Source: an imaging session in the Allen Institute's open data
# Inhibition in the visual cortex of a mouse that seemed to keep falling asleep

This mouse was meant to watch moving dots. For more than a third of the session it appears to have slept instead, with its eye partly open. The accident shows how one class of inhibitory neuron, the parvalbumin (PV) cell, behaves when the brain sleeps while the eye keeps sending images.

The PV cells had two kinds of activity. One was internal: surges lasting seconds, shared across visual areas, largest in a few cells and cut off at arousals. The other was visual, and on average it hardly changed. The cells answered the dots as strongly in sleep as in quiet waking, and favoured the same direction of motion.

No brain waves or muscle tone were recorded. Throughout, "sleep" means a state inferred from the eye and the body, and it may include deep drowsiness.

## The cells and the experiment

Most PV cells are fast-spiking basket cells. They pool input from many nearby excitatory neurons and return inhibition to those neurons' cell bodies. Their activity therefore reflects both how busy the local circuit is and how firmly it is being restrained.

The mouse was a female of four and a half months, head-fixed on a wheel, with no task or reward. Her PV cells made the calcium indicator GCaMP6s. Two-photon imaging in the Allen Institute's OpenScope programme followed them for 69 minutes, 141 to 279 µm deep, roughly in layer 2/3. Excluding fragments, noisy signals and cells seen twice left 45 cells. Five lay in primary visual cortex (V1), and the rest in three higher visual areas: 16 lateromedial (LM), 11 posteromedial (PM) and 13 rostrolateral (RL). Activity is given as the percentage rise in fluorescence above a cell's baseline.

Small grating patches first mapped each cell's receptive field, the part of the screen it responds to. Brief spells of gratings, grey and black followed. Then came 2,024 one-second presentations of moving dots on black, as a wide field, a small central patch, or both. All, 60% or occasionally none of the dots shared a direction.

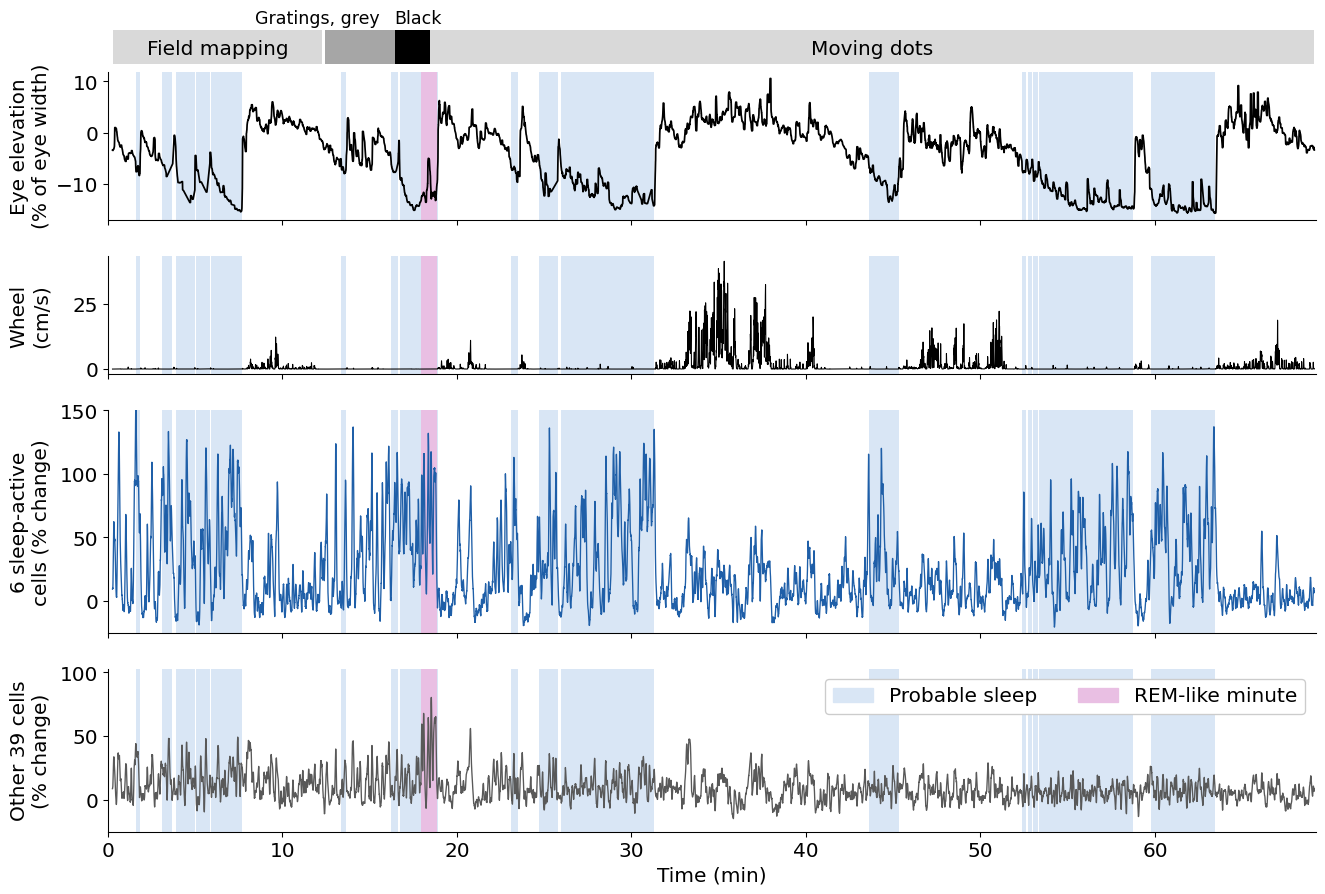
Five times, the mouse grew still and her eye sank over several minutes, by about 12% of its width. Each time it snapped back up and she began to move. These awakenings came 11 to 18 minutes apart. Periods with a still body and a lowered eye made up 37% of the session. In them the eyelid opening was 30% narrower than in quiet waking. The pupil, which was often hard to track in sleep, was 15 to 20% narrower during the dots but no narrower during mapping. Through two minutes of black screen it widened only modestly, staying below its waking size during the dots. Head-fixed mice are known to fall asleep often during imaging, and they can do so with open eyes (Turner and colleagues, 2020).

## PV cells surge together across areas, a few far more than the rest

PV activity was higher in sleep. During the dots, the population averaged 5% in quiet waking and 12% in sleep, close to the 14% it reached when the mouse moved. Twenty of the 45 cells were reliably more active in sleep, and one was less active.

The rise was very unequal. The six cells that gained most, called sleep-active here, went from 5% to 39%, while the other 39 went from 6% to 8%. Three of the six lay in PM, two in LM and one in V1. They are the top of a continuum, but a cell's place on that continuum was stable. The ranking of cells during receptive field mapping predicted their ranking during the later dots, with a correlation of 0.70.

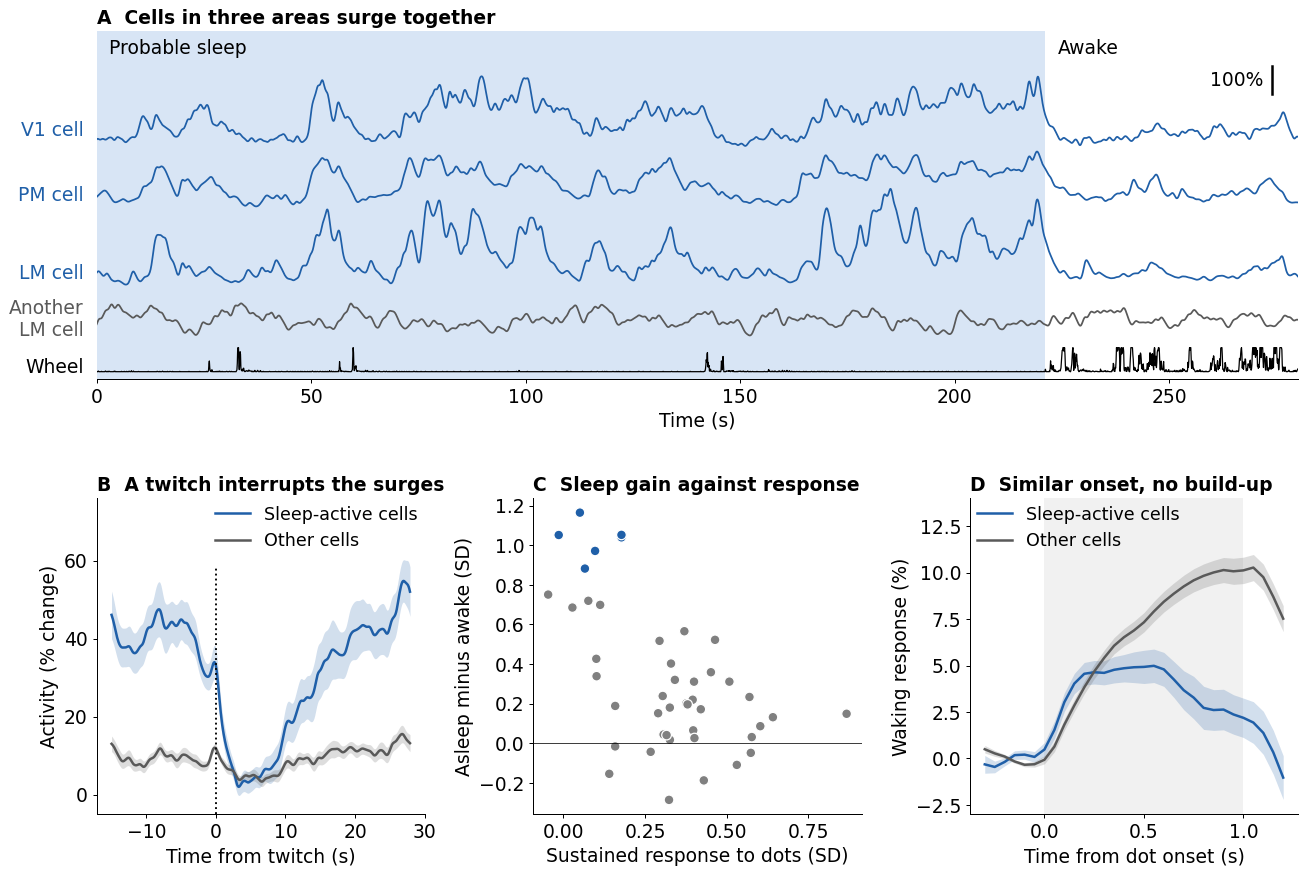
The sleep-active cells worked in surges (panel A). A typical surge lasted about 5 seconds, and successive surges were typically 13 seconds apart, with no strict rhythm. They came 3.9 times a minute in sleep and 1.1 times a minute in quiet waking. They continued in front of the black screen, so they needed no stimulus. The same cells surged nearly as often during movement, but only half as high. Most other PV cells joined the sleep surges weakly: 35 of the 39 rose, and that group averaged 15 points against 50 in the six.

The sleep-active cells resembled their distant counterparts more than their neighbours. In sleep, those in different areas correlated at 0.59 on average, and one PM cell and one LM cell reached 0.83. Their correlation with ordinary PV cells in their own area was only 0.29. The long-range coupling was about as strong in quiet waking. No area clearly led: the four rose and fell within a tenth of a second of one another.

Movement of the tissue is an unlikely explanation. Bright, apparently inactive specks did change by up to about a quarter across awakenings, so focus or blood volume shifted with state. During surges, however, those specks changed by only about 5% or less. Removing all of the surrounding glow left the correlation between areas at 0.56.

Such close agreement across areas suggests a common input. One candidate is the thalamus, which produces bursts of rhythmic activity called spindles during non-REM sleep. Other work shows that spindles recruit PV cells and that PV activity builds through slow-wave sleep (Niethard, Brodt and Born, 2021). That each surge here marks a cluster of spindles is a guess.

## The surges begin to fade before the body stirs

The sleep-active cells fell quiet on waking. Across seven abrupt awakenings, the five main ones and two shorter ones, they averaged 56% in the minute before and 5% in the minute after. Their activity fell on all seven occasions.

A smaller version of this happened within sleep (panel B). The mouse twitched the wheel 30 times without fully waking, typically for under half a second and about half a minute apart. The sleep-active cells dropped from 42% beforehand to 3% a few seconds afterwards, which is their waking level. The drop followed 26 of the 30 twitches, and recovery took about 20 seconds. A momentary movement thus marked a long gap in this source of inhibition.

The decline began before the movement. In the last two seconds or so before a twitch, the cells were already down to 30%. That early fall is modest, but it exceeded what randomly chosen moments of sleep produced. Since the indicator lags behind firing, the cells probably slowed earlier still.

This order suggests that an internal arousal signal both quiets the cells and releases the twitch. Sleeping mice are known to pass through fragile phases in which brief arousals cluster (Cardis and colleagues, 2021). Noradrenaline in their thalamus and cortex rises and falls every 30 to 50 seconds (Osorio-Forero and colleagues, 2022). The timing here fits that mechanism, although no transmitter was measured.

## The cells most driven by sleep have weak sustained responses to vision

The more a cell gained in sleep, the weaker its waking response in the second half of each dot presentation (panel C). With both effects scaled to each cell's variability, the rank correlation was −0.53. It was −0.56 when the sleep effect came from the separate mapping period. Part of this is a matter of noise, because large surges make a cell more variable. Without scaling, the correlation weakened to −0.36 but remained.

The six sleep-active cells gave a sustained rise of 2.9%, against 5.8% in the others, yet their first response was no weaker. When no wide field had come just before, both groups rose by about 4% in the first 0.3 seconds (panel D). Three of the six peaked within about 0.2 seconds, whereas the typical PV cell kept climbing for the whole second. Only one or two of the six had a clear receptive field, compared with 37 of the other 39, although surges can hide a faint field.

PV cells in these areas therefore seem to differ in how they weight sustained visual input against input that signals brain state. Cell type could contribute. In V1, putative basket cells are most active in synchronised resting states, while putative chandelier cells, a rarer PV type, prefer running (Bugeon and colleagues, 2022). That simple opposition did not appear here. Cells that gained more in sleep tended, if anything, to gain more during movement too (correlation about 0.3), and 38 of the 45 cells were more active during movement than in quiet waking.

## One REM-like minute produced the strongest activity of the session

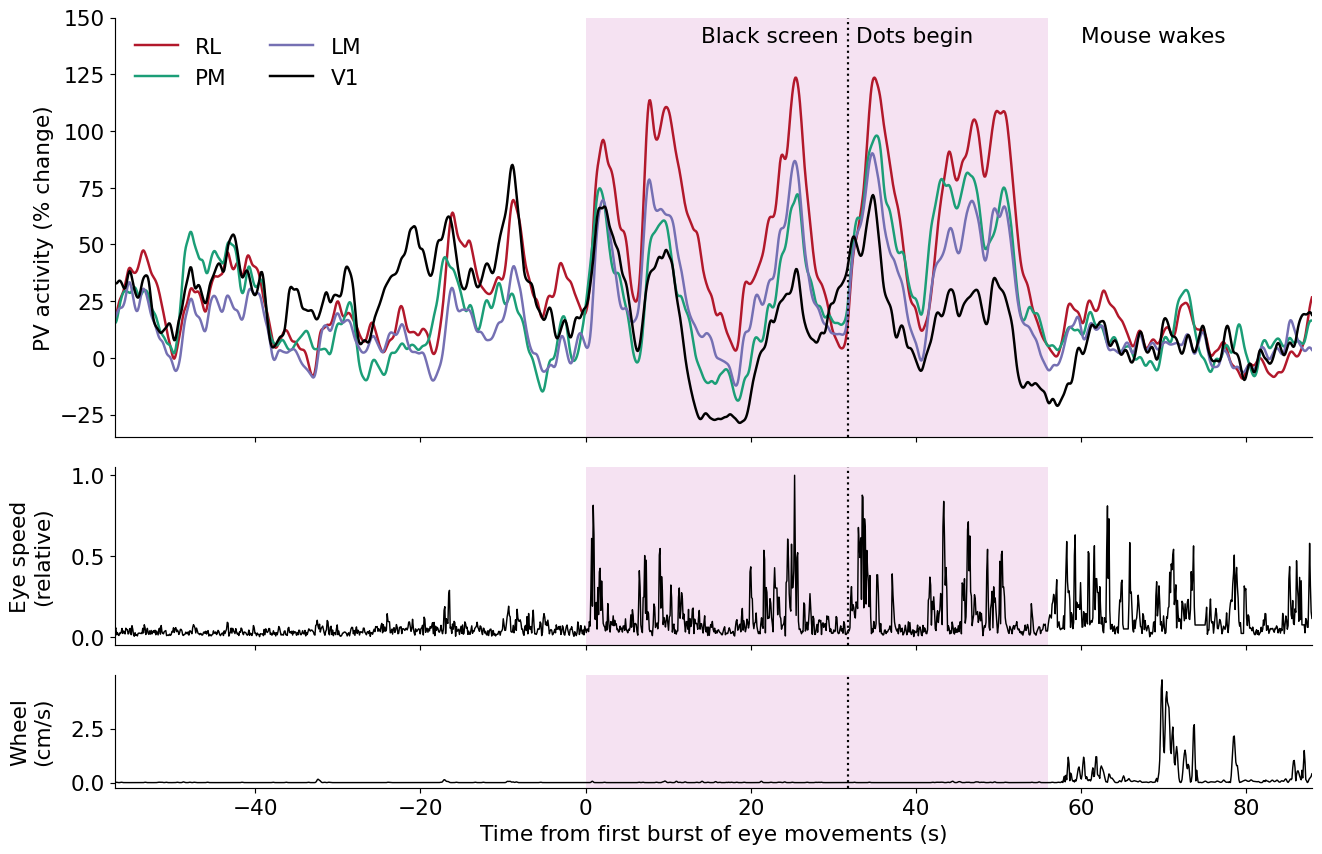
About 18 minutes in, facing the black screen, the sleeping mouse began to make bursts of rapid eye movements. Her eye jerked 34 times in 56 seconds, at least nine times the rate in other motionless sleep. The wheel did not move and the pupil stayed small. The episode ended in an awakening. This sequence strongly resembles rapid eye movement (REM) sleep.

PV cells in all four areas rose in five large waves, each accompanied by a burst of eye movements. Population activity followed eye speed with a correlation of 0.56, or about 0.8 allowing for a one-second lag, whereas large shifts in time gave at most 0.29. The highest wave reached 98%. The population never exceeded 68% in the rest of the session, or 62% during movement. Three of the five waves came before the dots began, so images sweeping across the retina cannot account for them.

These waves involved largely the same cells as the earlier surges, but shared the activity more evenly. The six sleep-active cells still peaked highest as a group, although their mean changed little from the preceding two minutes, from 61% to 69%. The other 39 more than doubled, from 16% to 37%. RL rose most, from 25% to 61%, followed by LM and PM. The V1 mean fell from 25% to 17%, almost entirely because of its one sleep-active cell. Blood vessels widen greatly in REM sleep (Turner and colleagues, 2020), and the resulting dimming may have deepened the dips between waves.

Other studies report that PV cells are more active in REM than in slow-wave sleep (Niethard, Brodt and Born, 2021), and that REM sleep strongly activates the back of the cortex (Wang and colleagues, 2022). This single episode suggests that the extra inhibition comes in pulses tied to eye movements. One possible source is the brainstem volleys that accompany those movements and travel on to visual cortex.

## Visual responses survive sleep

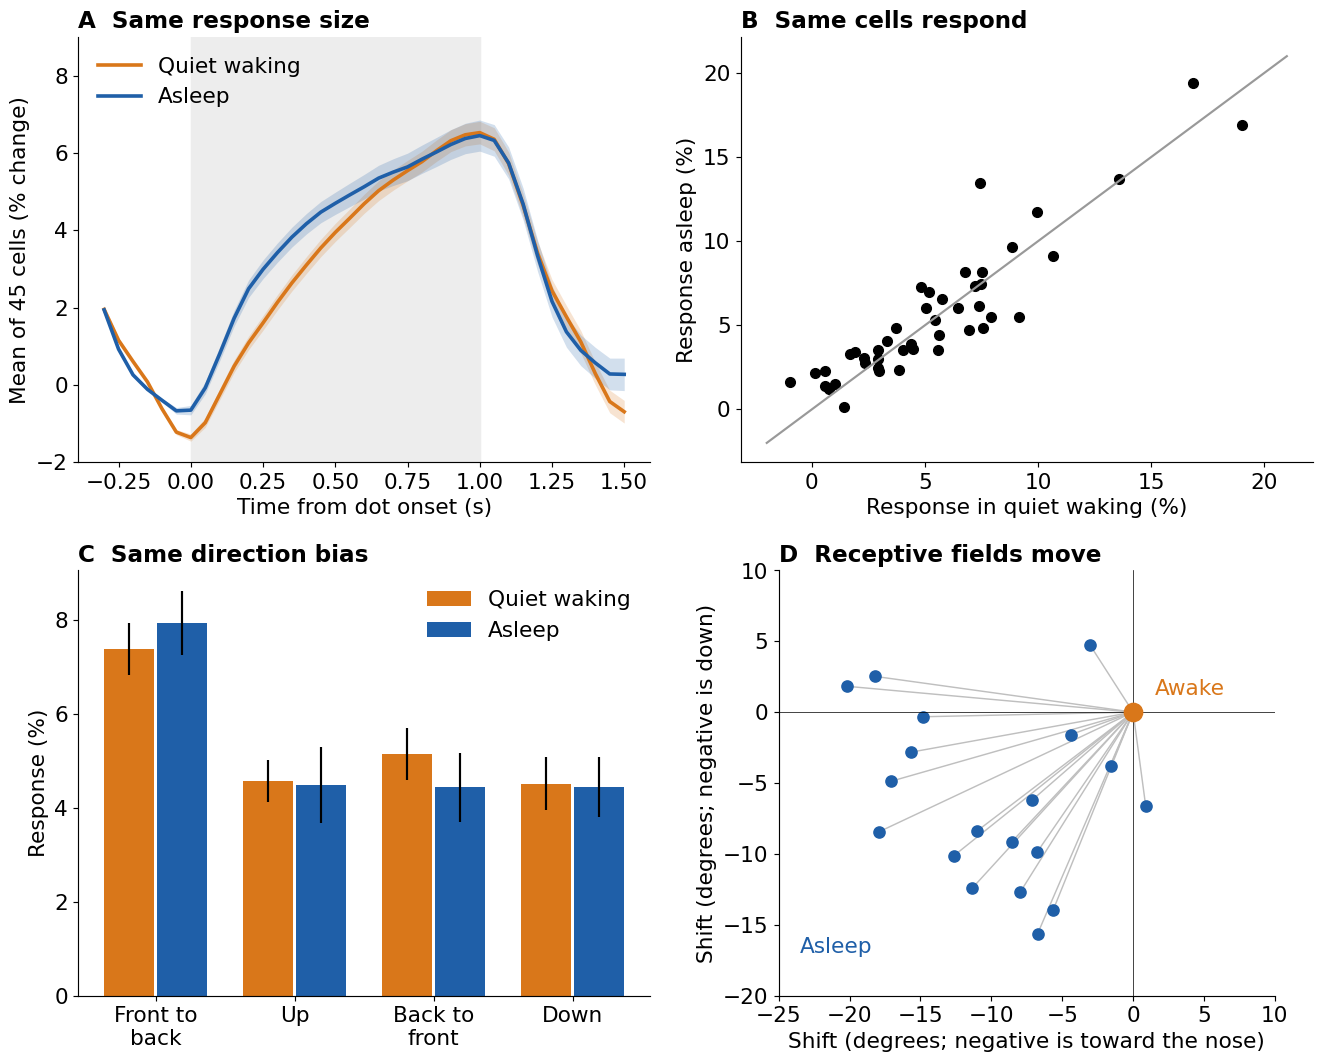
Wide-field dots excited 43 of the 45 cells and suppressed none on average. Four cells did respond less to the wide field than to the small patch alone, which may reflect suppression from the surround.

Sleep left the average response essentially intact (panel A). With stray screen light removed, the population rose by 5.4% over 496 presentations in quiet waking and by 5.6% over 588 in sleep. The ratio was 1.04, with a 95% interval of 0.90 to 1.21. Individual cells kept their relative strengths, with a correlation of 0.91 between states (panel B). The two states gave similar responses early, midway and late in the session, so slow drift does not explain the match.

The response reached half its height sooner in sleep, at 0.28 seconds against 0.42. This need not mean faster transmission. Each response rides on the decay of the previous one, and when patch-only trials served as the reference, both states gave 0.38 seconds. By that same reference, the sleeping response was 0.94 times the waking one. Running raised responses 1.2- to 1.4-fold, which was within chance.

The eye's own response to motion did weaken. It drifted along with horizontally moving dots in waking, and in sleep this following reflex shrank to about 40% of its size.

Visual signals evidently still passed through the thalamus and reached inhibitory cells in the higher areas. In mouse auditory cortex, sleep dampens responses to sound while preserving their pattern, and responses fail more often when spindle activity is high (Muller and colleagues, 2025). Here dampening appeared only during surges. Against the patch-only reference, ordinary PV cells responded about a third less during strong surges than in the lulls between them, which could reflect a gate on their input or saturation of the indicator. Bright dots on black may otherwise be strong enough to overcome a partly closed thalamic gate. Quiet waking also included some drowsiness, since surges sometimes began before the eye had sunk, and that would narrow any difference between the states.

## Inhibition favours front-to-back motion in both states

The cells shared a preferred direction (panel C). Of 42 cells whose response depended on direction, 32 preferred dots moving from front to back, the way the world streams past a mouse moving forward. All ten tuned cells in PM did so. Front-to-back motion evoked about twice the response of the other directions in PM and RL, but only 1.3 to 1.4 times the response in LM and V1.

The bias required neither running nor alertness. Across the population it was 1.6-fold in quiet waking and 1.8-fold in sleep. It also outlasted the weakening of the eye's following reflex, which argues against eye movements as its cause.

Single cells were poor reporters, with direction explaining about 2% of a typical cell's variation between trials. Together they did better. On held-out trials, the population identified which of four directions had been shown 52% of the time in waking and 49% in sleep, against 25% by chance. The waking pattern applied to sleeping trials still scored 45%. Sleep did cost something when all the dots moved in unison, where accuracy fell from 66% to 53%.

Because PV cells pool their neighbours' output, a shared preference probably reflects a bias in the surrounding excitatory population or its inputs. Another inhibitory class in V1, the VIP cells, favours front-to-back motion of faint gratings (Millman and colleagues, 2020). The bias here may be a standing property of the wiring. One possible use is to damp the visual motion that the animal's own travel most often produces.

The cells showed no overall preference for orderly motion. Dots moving at random evoked 7.5%, against 5.1% for dots moving in unison, though the random condition had only 44 trials.

## Receptive fields slide across the screen as the eye sinks

Thirty-eight cells had a detectable receptive field, typically about 40° wide. The mouse slept through more than a third of the mapping, which spanned a single cycle of sleep and waking. The fields remained, but in a different place (panel D). In the 19 cells measured well in both states, they moved a median of about 9° toward the nose and 7° downward. Eighteen moved toward the nose and 16 moved down. Pooled over 32 well-mapped cells, the shift was 11°, while shuffling sleeping and waking trials never produced more than 6°.

The fields crept downward as the eye sank and jumped back up by about 14° when the mouse woke. The simplest explanation is that each cell kept its place on the retina while the eye rotated. This agreement also indicates that the lowered eye seen by the camera was a real change of gaze.

Field position limits what this session can say about its intended question, how motion in a central patch interacts with motion around it. No cell reliably signalled the patch's direction, or its direction relative to the surround. However, only 2 of the 32 well-mapped fields were centred within 15° of the patch's centre. Most cells were looking elsewhere, so the negative result carries little weight.

## What this suggests about the circuit

In this one mouse, PV cells in four visual areas kept reporting motion through probable sleep, while internal signals added activity that could be many times larger than the visual response. During ordinary sleep that activity was strongest in a few cells acting in concert. During the REM-like minute it became large in much of the population.

The sample is small, and focus drifted enough that most cells changed markedly in brightness over the hour. The comparisons across repeated awakenings are therefore firmer than the differences between areas. Excitatory cells were not recorded and perception was not tested, so the consequences of this inhibition remain unknown. If the pattern is general, strong visual signals still reach the cortex of a mouse sleeping with open eyes, and they meet a circuit whose inhibition is being set largely from within.

